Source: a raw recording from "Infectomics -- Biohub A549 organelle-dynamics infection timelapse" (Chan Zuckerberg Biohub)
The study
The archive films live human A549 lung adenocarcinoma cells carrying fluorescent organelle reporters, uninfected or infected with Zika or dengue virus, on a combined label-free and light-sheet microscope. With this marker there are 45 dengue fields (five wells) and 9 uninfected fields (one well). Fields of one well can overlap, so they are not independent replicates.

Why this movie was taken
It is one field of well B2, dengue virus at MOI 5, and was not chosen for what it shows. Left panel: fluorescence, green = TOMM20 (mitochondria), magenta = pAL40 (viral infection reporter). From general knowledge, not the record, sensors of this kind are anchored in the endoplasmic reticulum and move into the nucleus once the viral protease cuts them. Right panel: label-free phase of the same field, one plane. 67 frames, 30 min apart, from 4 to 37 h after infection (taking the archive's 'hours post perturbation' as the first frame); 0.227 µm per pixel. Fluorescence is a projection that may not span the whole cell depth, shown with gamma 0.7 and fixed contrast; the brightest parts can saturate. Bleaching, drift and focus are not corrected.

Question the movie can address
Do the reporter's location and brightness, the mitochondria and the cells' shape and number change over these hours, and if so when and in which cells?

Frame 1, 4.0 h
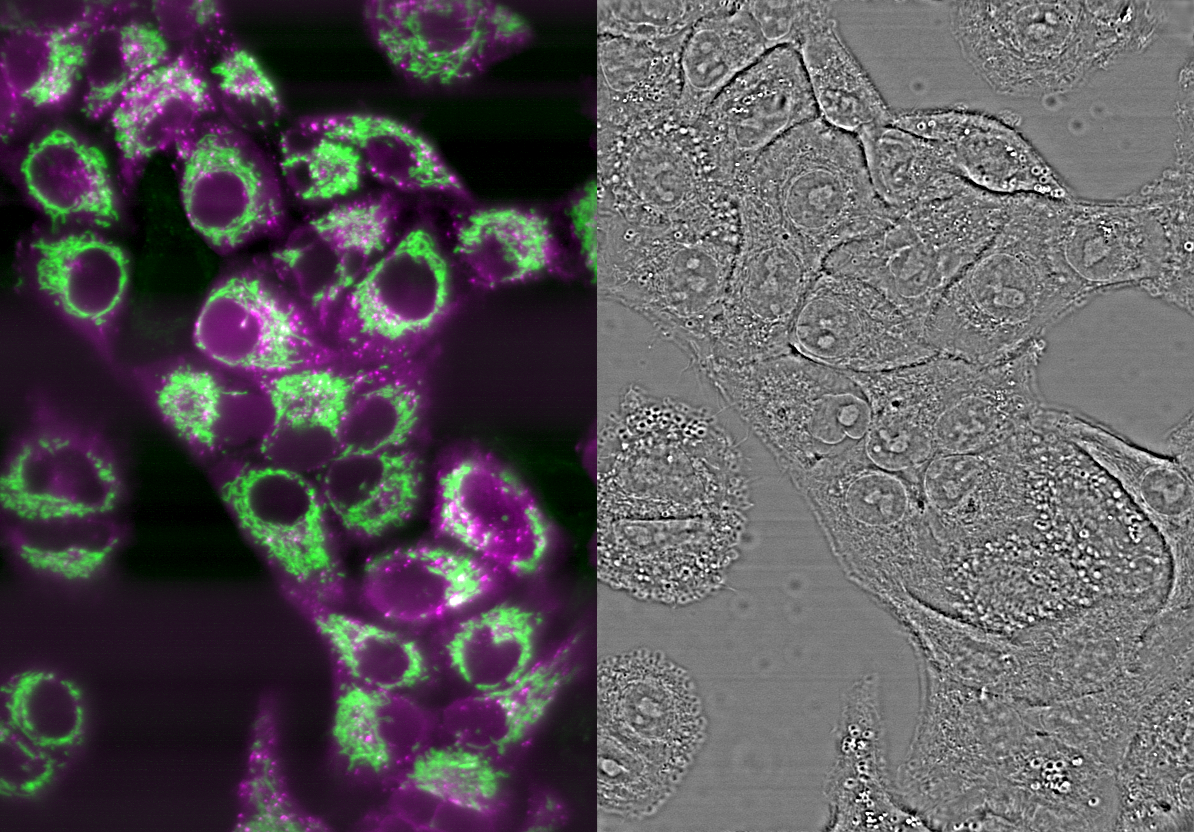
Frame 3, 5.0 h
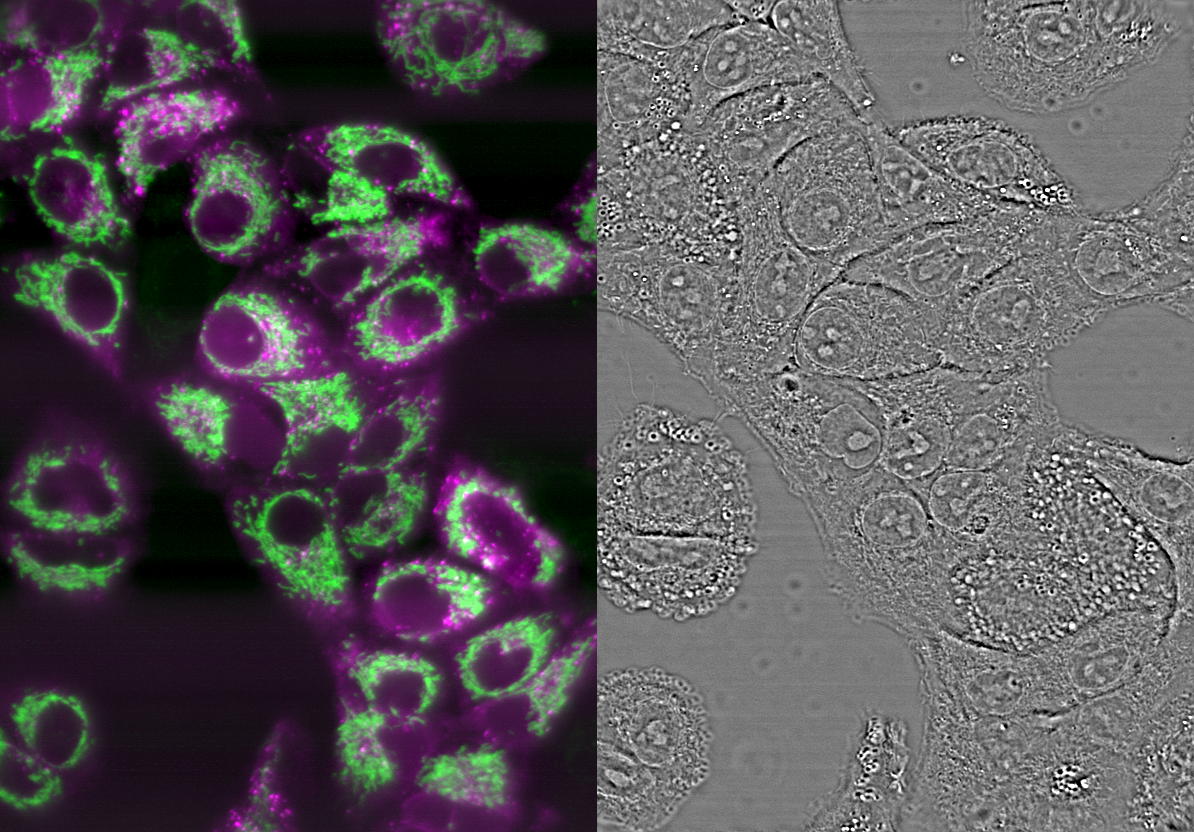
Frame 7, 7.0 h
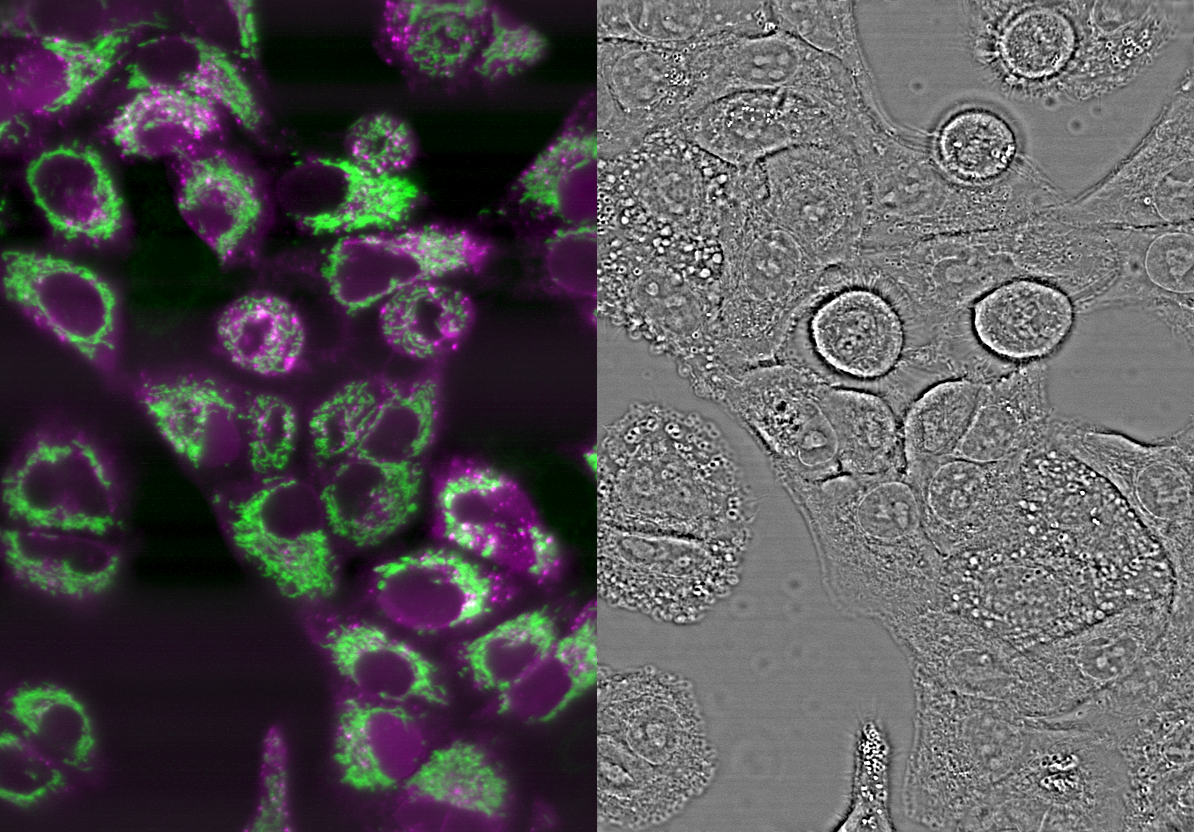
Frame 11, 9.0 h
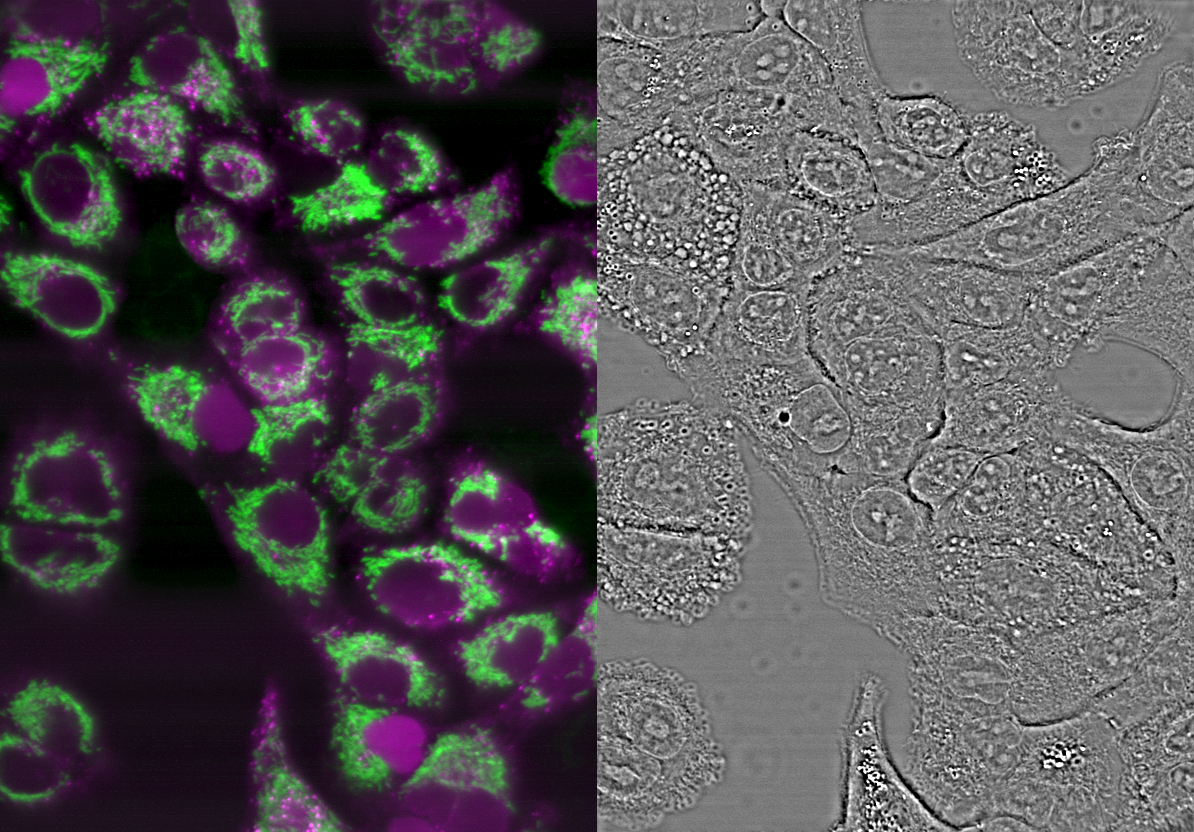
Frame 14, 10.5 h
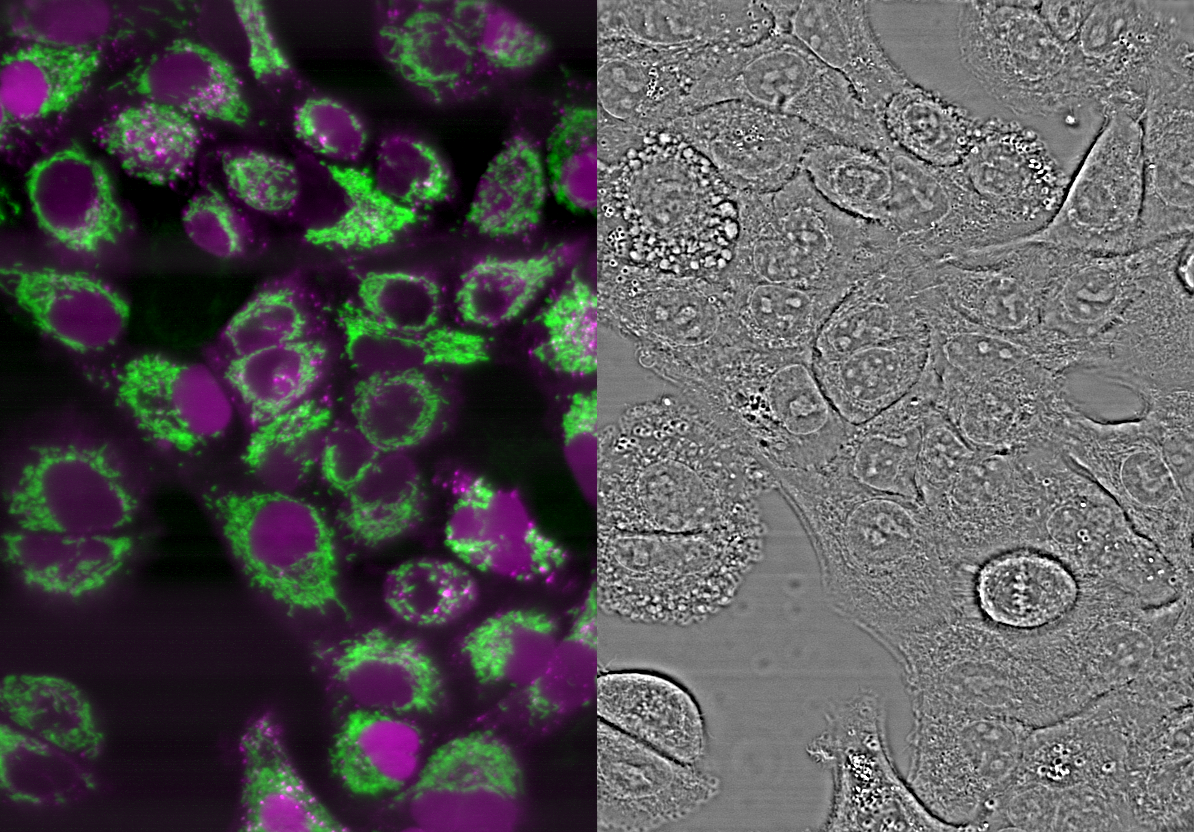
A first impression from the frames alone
The six lasting dark-nucleus cells appear to be three sister pairs from three adjacent mothers that divided within about 1.5 h of each other. Seen: following cells by eye, the left central sphere (7-7.5 h) gives the central dark pair, the right sphere gives the upper-central and right-margin dark pair, and the neighbour dividing by 8.5 h gives the upper-left dark pair. All six stay dark past 20 h while nuclei around them fill. Other cells dividing at about the same time, such as the notch cell, give daughters that fill, so mitosis at that time is not sufficient. Inference: the mothers may be one clone with similar cell-cycle phase, and resistance or delay was set before about 7 h and inherited by both sisters. Candidates are low viral entry, primed interferon signalling, or a shared sensor or expression trait. Six unrelated chance escapes look less likely, but a local patch of low virus exposure could also do it.

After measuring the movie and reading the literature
Sister cells share whether dengue sensor fires
In dengue-treated cultures, all 21 sister pairs we followed agreed on whether their infection sensor switched on (12 pairs on, 9 off when assessed), including the six off cells in this film, so the state usually seems settled in the mother before she divides, though whether off cells lack virus was not tested.

What could not be tested comes first. No viral RNA, NS3 or interferon readout exists, so the cause of darkness is unknown, and the pairs were picked by eye rather than from a full survey.

Most tracked families move the dengue sensor into the nucleus at about 11-13.5 h. The reader said six cells that do not are three sister pairs. Followed frame by frame, they are: mothers A and B round at 7.0 h, C at 8.0 h, each giving two daughters still dark at 20 h. The B pair is delayed rather than resistant: both sisters climb together from about 20 h, weakly. A stays dark to 37 h, and C's four granddaughters also do.

Lineage or place? In this field 9 of 9 first-generation pairs agree, three dark and six filled (F2 by eye). Random pairing would give three complete dark pairs in about 1% of draws or fewer. The nearest tracked non-sister agrees for only 9 of 17 cells. In A3, two touching, equally puncta-rich mothers dividing at about 6 and 6.5 h give opposite pairs. Counting two nested pairs in lineage C, ten pairs in four other wells, and those judged by eye, 21 of 21 pairs agree: 12 filled, 9 dark, the dark ones in three wells. Concordance is of state, not of exact timing: sister onsets are closer than non-sister onsets only at p = 0.052, and some sisters differ by 1-2 h.

The simplest reading is ordinary: by 6-8 h the mother had or lacked established replication and mitosis passed that on. Dark cells hold about twice the cytoplasmic reporter of filled cells, so the sensor is present, but an unresponsive sensor is not excluded. Mitochondrial texture, tried as a second marker, was inconsistent and partly against the uninfected reading. Nominal MOI 5 makes unexposed cells unlikely, leaving room for a heritable low-permissive state.

The inference of one synchronous clone is not supported: filling mothers divided at the same time, A and B families differ in reporter level, B diverges, and the dark mothers are not clustered.

Projection and blur can hide weak cleavage but would not sort cells by sisterhood.

The record reports none of this. The nearest paper films a similar sensor with onset near 8 h (PMC9640912); heritable sister-shared innate responses are known (PMC9910831; PMC13307960). What is left as new is the filmed sister agreement for dengue sensor activation: a modest new case of a known kind.

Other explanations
1. Heritable low permissiveness (entry factor, primed interferon state) set before division (about 20%). For: nominal MOI 5, darkness through two generations and to 37 h in lineage C, continued division. Against: the B pair eventually fills; in A3 two look-alike neighbours split. Untested: no RNA, NS3 or interferon-gene readout.
2. Sensor failure or uncleavable sensor inherited by sisters (about 10%). For: no independent infection marker; A keeps bright cytoplasmic reporter with a dark nucleus throughout. Against: B's sensor responds late; A3's X and Y have similarly punctate bright sensor yet only Y fires. Mitochondrial texture, tried as an independent marker, failed: coherence in dark cells is above filled in B2 and A3 (0.57-0.58 against 0.51-0.52) but below in B3 (0.53 against 0.56), and the uninfected control is lowest (0.50), the opposite of what 'dark = uninfected' predicts.
3. Local patch of low virus exposure (about 4% as sole cause). Against: nearest tracked non-sister agreement is only 9 of 17; A3 and B3 dark cells touch filled neighbours. For: two of the six dark cells do have a dark nearest non-sister.
4. Independent chance escapes: about 0.5-1% under random pairing in this field.
5. Tracking, projection or display artefact: under 1% for the three main pairs. Projection and out-of-focus reporter raise a dark nucleus to N/C about 0.5, so weak sensor cleavage could be hidden, and overlap corrupted some values, but neither would sort cells by sisterhood. Saturation affects only bright nuclei. Bleaching lowers all cells alike.

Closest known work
Nearest opened: PMC9640912 (passages): ER-anchored dengue-protease reporter FlavER in live U2OS cells; nuclear signal starts at about 8 h, half-maximum about 14 h on average, no increase in mock cells. Same sensor principle and timing; no sister or lineage analysis in the passages read.
PMC9910831 (opened, passages): early type I interferon responders are transiently heritable (fluctuation test); sisters inferred from proximity, 77% of putative pairs had only one responder. Same idea of a pre-set heritable antiviral fate; differs in mouse fibroblasts, poly(I:C), no lineage filming, no dengue.
PMC13307960 (opened, passages): heritable innate-immune expression in macrophages; concordant daughter pairs about 10 times likelier than discordant for IL1B. Same sister logic; TLR stimulation, not virus.
PMC6798124 and PMC5697845 (abstracts only, not opened): single-cell influenza MOI and interferon; another dengue protease translocation sensor.
Left as new: filmed sister concordance of dengue sensor activation, 21 of 21 pairs, with dark pairs in three wells. Ten searches found none in print; the search covers titles and abstracts only.

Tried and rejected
Automatic nuclear finder: usable for population N/C, but includes gaps between cells, so its low tail was not used to count dark cells; one dengue time point gave undefined values. C1 values above 1.3 at 10-12 h rejected as mis-centring; X1 single value 2.66 at 13.5 h rejected, with 0.77 and 0.49 on either side; early Y values include overlying mitochondria. Late B3 low-pair crops drift to the nuclear edge. Sister onset similarity: tested, borderline, not claimed (p = 0.052). D sisters differ by 1 h, and Y sisters fill about 2 h or more apart, Y2 first, so concordance is of state, not exact timing. Mitochondrial texture: inconsistent between wells and against the uninfected reading. Clustering of dark mothers: not significant. A possible discordant pair in A3 proved at full rate to be two concordant pairs. Adjacent look-alike cells with opposite states (A3, and seemingly B4) were not counted because their relation predates the film.

